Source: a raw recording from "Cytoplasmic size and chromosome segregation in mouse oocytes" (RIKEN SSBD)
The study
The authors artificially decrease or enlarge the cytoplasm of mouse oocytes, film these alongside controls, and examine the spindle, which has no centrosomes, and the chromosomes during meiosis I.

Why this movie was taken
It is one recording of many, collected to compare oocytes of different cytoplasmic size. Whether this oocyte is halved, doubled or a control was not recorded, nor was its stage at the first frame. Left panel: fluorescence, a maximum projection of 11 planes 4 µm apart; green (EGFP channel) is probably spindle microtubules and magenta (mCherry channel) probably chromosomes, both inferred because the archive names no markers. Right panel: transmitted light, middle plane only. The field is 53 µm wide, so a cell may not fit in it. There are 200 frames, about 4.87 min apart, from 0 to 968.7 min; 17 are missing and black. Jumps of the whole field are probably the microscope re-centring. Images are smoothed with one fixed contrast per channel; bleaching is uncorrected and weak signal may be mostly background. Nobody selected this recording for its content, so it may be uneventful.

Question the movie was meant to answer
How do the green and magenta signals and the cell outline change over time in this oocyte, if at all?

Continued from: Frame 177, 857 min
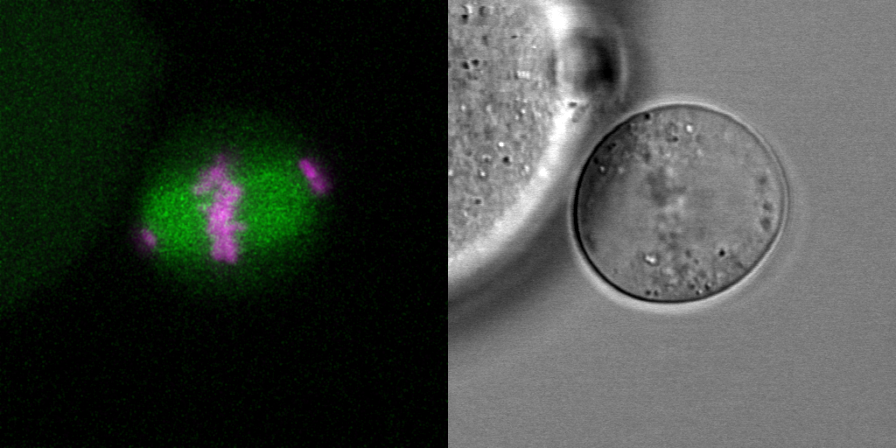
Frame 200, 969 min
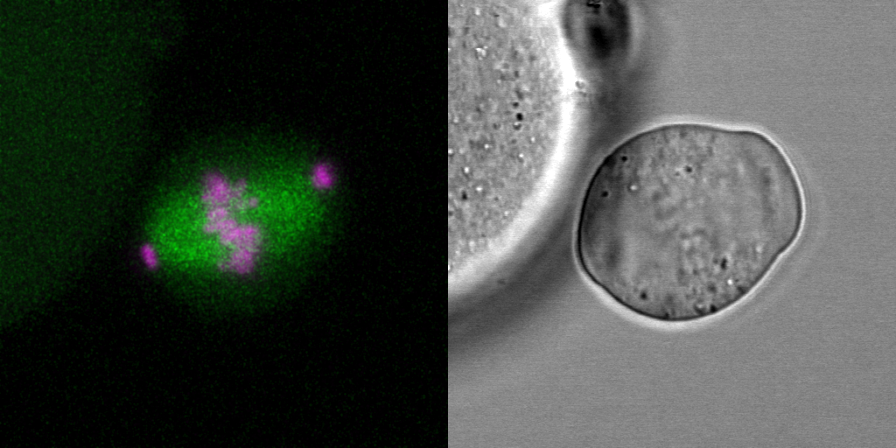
The polar body ends the recording still in a metaphase-like state, while its cortex deforms over the spindle ends. It keeps one equatorial chromosome band between two microtubule caps for nearly two hours after 857 min. The band loosens at 949 and 969 min but does not split into two sets, so tilt or weakening alignment is more likely than anaphase. The spindle axis rocks repeatedly, within a range of about 60°, probably again with the whole cell.

The end chromosomes never congress, and lie about 21–22 µm apart. The cell slowly lengthens along the spindle, to about 27 by 22 µm by 930–950 min. It is still a smooth oval at about 890 min; faint corners appear near its ends by 905–915 min, the ends are clearly angular by 935–949 min, and by 969 min a broad bulge with shoulders covers the chromosomes facing away from the oocyte. In mouse eggs, chromatin near the cortex triggers local actin and myosin remodelling through RanGTP (PMC8448345), which could explain this bulge. Spindle pushing or early blebbing are alternatives; no furrow closes.

The oocyte's meiosis II spindle stays out of view, so its fate is unknown.

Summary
The mouse oocyte completed meiosis I without centrosomes and entered meiosis II, and its polar body built a spindle too. The nucleus broke down between 10 and 15 min, probably through CDK1 activation. By 58 min chromosomes surrounded a ball of probable microtubules, which elongated from about 92 min into a bipolar spindle by 112–122 min. Congression was slow and uneven: at 258 min a chromosome still lay near one spindle end, the band narrowed and spread again between 277 and 326 min, and a narrow plate was settled only by 375–380 min. Chromosomes separated between 487 and 492 min, probably through separase activity, as the polar body began to protrude and the spindle swung from parallel to perpendicular to the cortex. The furrow then squeezed the midzone to about 3 µm by 560 min, and the microtubule bridge was gone by 579 min.

The oocyte assembled a meiosis II spindle by 638 min without visibly rebuilding a nucleus, then its spindle left view. The large polar body formed its own bipolar spindle by 657 min. Chromosomes scattered around 696–711 min, partly because the spindle tilted, and moved between plate and poles until about 823 min. The polar body then stayed metaphase-like to 969 min, with chromosomes stranded at both ends.

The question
The movie answers this clearly for meiosis I and partly overall. The mCherry signal goes from rimming the nucleolus (0 min) to separate bodies (58–258 min), a plate (380 min), two sets (492–560 min) and meiosis II chromosomes (613–638 min). The EGFP signal goes from diffuse to ball, spindle, midzone and new spindles. The oocyte, about 55 µm across at first, stays rounded, with one flank flattened from 195 min, then protrudes a polar body from 492 min; that cell rounds up, and its cortex deforms from about 905 min. The oocyte's meiosis II outcome is not shown. Its diameter suggests a reduced cytoplasm, but with its size class unrecorded this single recording cannot show an effect of cytoplasmic size.

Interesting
1. The polar body holds a bipolar spindle for about five hours (657–969 min). It may have inherited enough cytoplasm, including Emi2, to arrest like an egg. The spindle is clear; the cause is a guess. In two other recordings, of cells about 55 and 60 µm across, large polar bodies also hold spindles to the end, whereas in a large cell that began with two nuclei the polar body collapses and loses its microtubule signal between about 880 and 930 min. Compare polar bodies of different volumes, measure CDK1 activity and deplete Emi2.

2. Chromosomes in the polar body exchange between plate and poles. One end group moves inward at 672–682 min, several leave the oocyte-facing end by 793 min, and a pair reaches the other end between 798 and 823 min while the spindle keeps its length. Attachments are therefore probably unstable, and one-pole attachment explains the pair better than trapping at the cortex; I have moderate confidence, because tilt adds to the movements. The end groups then persist where the cortex bulges at 969 min, and a link through local actomyosin is a guess. Label kinetochores, test cold-stable attachments, image actin and inhibit Ran. Chromosome counts would test whether the meiosis I flank chromosome missegregated.

3. The meiosis I spindle lies parallel to the cortex until 487 min and is perpendicular by 501 min, while the protrusion forms beside it and then receives one chromosome set. In mouse meiosis II, furrow contraction and cortical attraction of chromosomes drive such a rotation (PMC8448345); most meiosis I spindles are already perpendicular (PMC6168559). Late rotation or a small oocyte might explain the unusually large polar body; I have low confidence in either. Track surface beads to separate cell rolling from spindle rotation, and measure complete cell volumes.

